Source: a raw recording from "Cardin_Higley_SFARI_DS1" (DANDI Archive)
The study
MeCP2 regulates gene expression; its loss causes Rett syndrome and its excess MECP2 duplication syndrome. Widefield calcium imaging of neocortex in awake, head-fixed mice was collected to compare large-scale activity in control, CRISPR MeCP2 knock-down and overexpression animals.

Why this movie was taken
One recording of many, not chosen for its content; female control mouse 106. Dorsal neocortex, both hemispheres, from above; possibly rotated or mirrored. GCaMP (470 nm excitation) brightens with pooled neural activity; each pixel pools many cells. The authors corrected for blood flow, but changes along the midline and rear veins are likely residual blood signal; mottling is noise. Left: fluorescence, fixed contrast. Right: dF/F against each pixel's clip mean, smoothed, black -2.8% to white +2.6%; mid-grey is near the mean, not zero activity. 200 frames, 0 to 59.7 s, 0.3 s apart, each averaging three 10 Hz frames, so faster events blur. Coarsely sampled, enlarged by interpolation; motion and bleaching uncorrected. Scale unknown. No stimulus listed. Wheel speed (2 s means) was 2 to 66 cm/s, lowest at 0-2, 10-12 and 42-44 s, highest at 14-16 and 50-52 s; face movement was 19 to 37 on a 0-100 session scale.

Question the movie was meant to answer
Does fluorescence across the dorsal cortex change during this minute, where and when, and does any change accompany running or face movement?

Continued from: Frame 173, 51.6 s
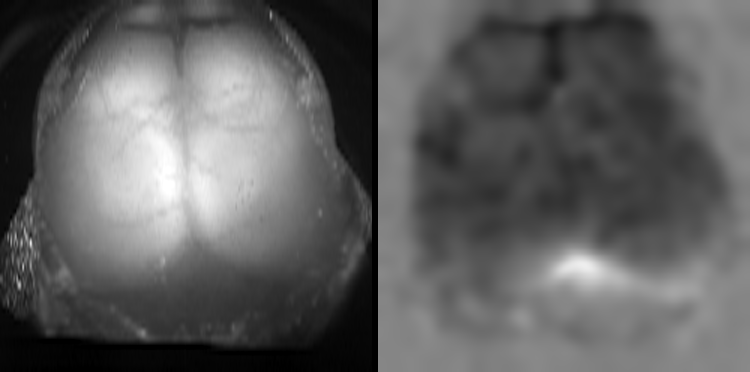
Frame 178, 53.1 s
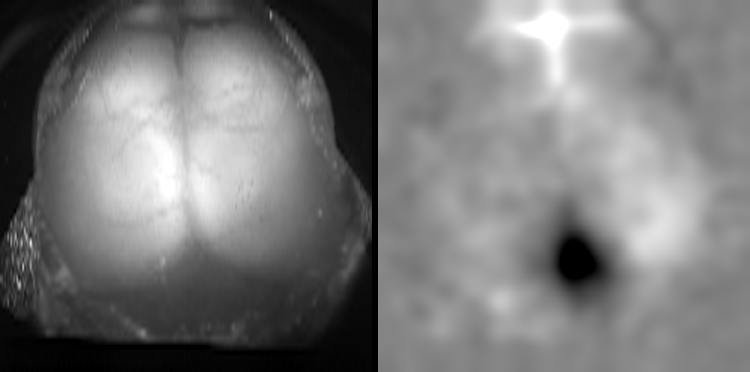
Neurons across both hemispheres probably regain activity after the fast running period, but unevenly, with one hemisphere leading. The dip deepens slightly at 51.9 s, darkest at spots along the superior sagittal sinus, and partly lifts by 52.2 s. From 52.5 s central and lateral cortex of one hemisphere brightens ahead of the other. By 53.1 s GCaMP is above its mean over much of both hemispheres, highest there in a band reaching lateral and rear cortex, probably somatosensory to visual areas. This asymmetry persists over three samples away from the midline, so local activity is more plausible than in the briefer event at 20.1 s, although brain tilt remains possible. Wheel speed averages only 13 cm/s from 52 s, so this rise does not need fast running.

The probable confluence is bright again at 52.2 s, then flips deeply dark at 52.8 s and shrinks by 53.1 s. Its filling therefore follows the dip's onset and cannot have started it. Cortical dimming lasting over a second, past the listed fast period, fits delayed blood inflow or reduced firing with slowing. The frontal border and olfactory bulb region turn from dark to bright, so movement probably contributes to the frontal peak.

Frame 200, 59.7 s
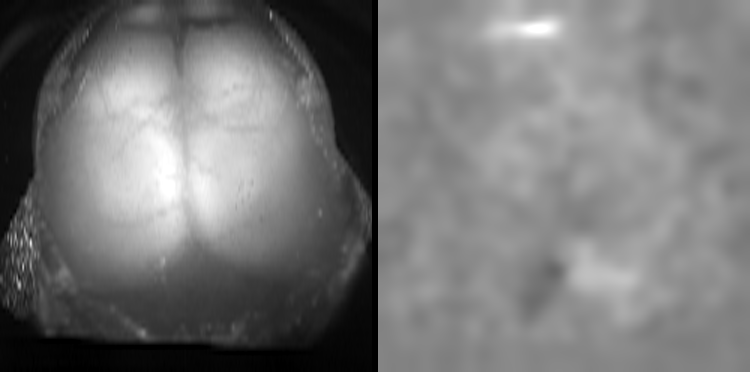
Neurons across the cortex probably share one more strong rise, then end the minute with brief fluctuations. At 53.4 s the one-sided rise becomes bilateral, reaching about 1.4% above the mean with matching peaks in rear lateral cortex of both hemispheres, probably visual areas. It fades by 53.7 s and is below the mean at 54.0 to 54.3 s. At 56.1 to 56.4 s central cortex of the formerly leading hemisphere is slightly brighter again while the probable confluence and one transverse sinus fill deeply, so sinus filling cannot explain it. By 56.7 s the rise is nearly bilateral, at about 0.8%, and it reverses to 0.8% below the mean by 57.3 s. Cortex is modestly high from 58.8 s, and the confluence, dark again at 59.4 s, has cleared by 59.7 s. The frontal border stays bright throughout, but no lasting in-plane brain shift accompanies it.

Over the minute, cortical fluorescence changes in brief, mostly bilateral swings plus two lows of nearly 3 s. In 2 s averages it is higher when the mouse runs faster (rank correlation about 0.65): roughly 0.65% below the mean under 10 cm/s and 0.2% above it at 30 cm/s or more. The link is strongest along the midline and medial cortex, where sinus blood weighs most. Face movement shows a weaker link (0.44) that is largely shared with running.

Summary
Cortical neurons share thalamic, callosal and neuromodulatory drive, so distant areas can rise and fall together. GCaMP reports their pooled calcium, while haemoglobin in vessels absorbs some of the light. Here both hemispheres fluctuated together by 1 to 2%, usually for about a second. The strongest broad rise came at 13.8 s (about 1.7%), peaking in medial frontal and central cortex; others came at 3.6 and 53.4 s (about 1.4%), and at 20.4, 28.2, 33.9, 38.4 and 44.1 s (about 1%). Two lows lasted nearly 3 s (10.8 to 13.2 s and 41.1 to 43.5 s), with paired dips in probable motor and limb somatosensory cortex, and ended abruptly. The deepest dips came at 42.6, 47.1, 48.3 and 51.9 s.

The venous sinuses swung more strongly. The probable confluence was dark through most of both long lows and mostly bright from 31.2 to 40.8 s, during sustained running. The sagittal sinus tracked cortex closely, whereas the confluence sometimes moved against it, as at 13.8 and 51.6 s, so its filling cannot explain every cortical swing.

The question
Yes, fluorescence changes across both hemispheres, and it accompanies running. In 2 s averages, cortex was brighter when the mouse ran faster (rank correlation about 0.65; no time shift of the wheel trace matched it). It averaged about 0.65% below its mean below 10 cm/s and 0.2% above it at 30 cm/s or more. Another recording from this mouse and one from another control show the same direction (about 0.5 in each). The link is strongest along the midline and medial cortex. It is loose moment to moment: both fastest periods contain a rise followed by a dip, and the 53.4 s rise came at 13 cm/s. Face movement was more weakly related (0.44), mostly because it rose with running (0.22 once speed is allowed for).

How much is neuronal remains uncertain. In other mice, running onset lowers haemoglobin in the large draining and dural veins [PMC11931294] and gives widefield responses even with calcium-insensitive GFP [PMC12119086], so residual blood signal alone could produce part of the link.

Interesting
1. Slow running, dark midline sinuses and paired central dips occur together in all three slowest periods, and again when this mouse stands still in another recording. Sinus refilling plus reduced movement-related firing would explain it. I am fairly confident of the pattern, but not of the neuronal share. A calcium-insensitive fluorophore, or electrophysiology in limb cortex, would separate them.

2. Paired central cortex stays relatively bright at 30.9 s while the midline veins are deeply dark. After the vein, frontal-border and lateral signals are allowed for, these patches vary with face movement (about 0.5) rather than with running (about 0.2). This is the best candidate here for local neuronal activity, but confidence is moderate because I looked for it after seeing it. Frame-by-frame face and limb video would test it.

3. The probable confluence reverses within 0.3 s (30.6 to 31.2 s and 37.8 to 38.4 s), while its bright state can last seconds. Pressure pulses on top of slower changes in venous volume could explain this. In-plane brain shifts are too small to change most cortical signal by more than about 0.3%, so they cannot cause the large swings, but tilt or motion in depth could. Green reflectance and focus tracking would help.

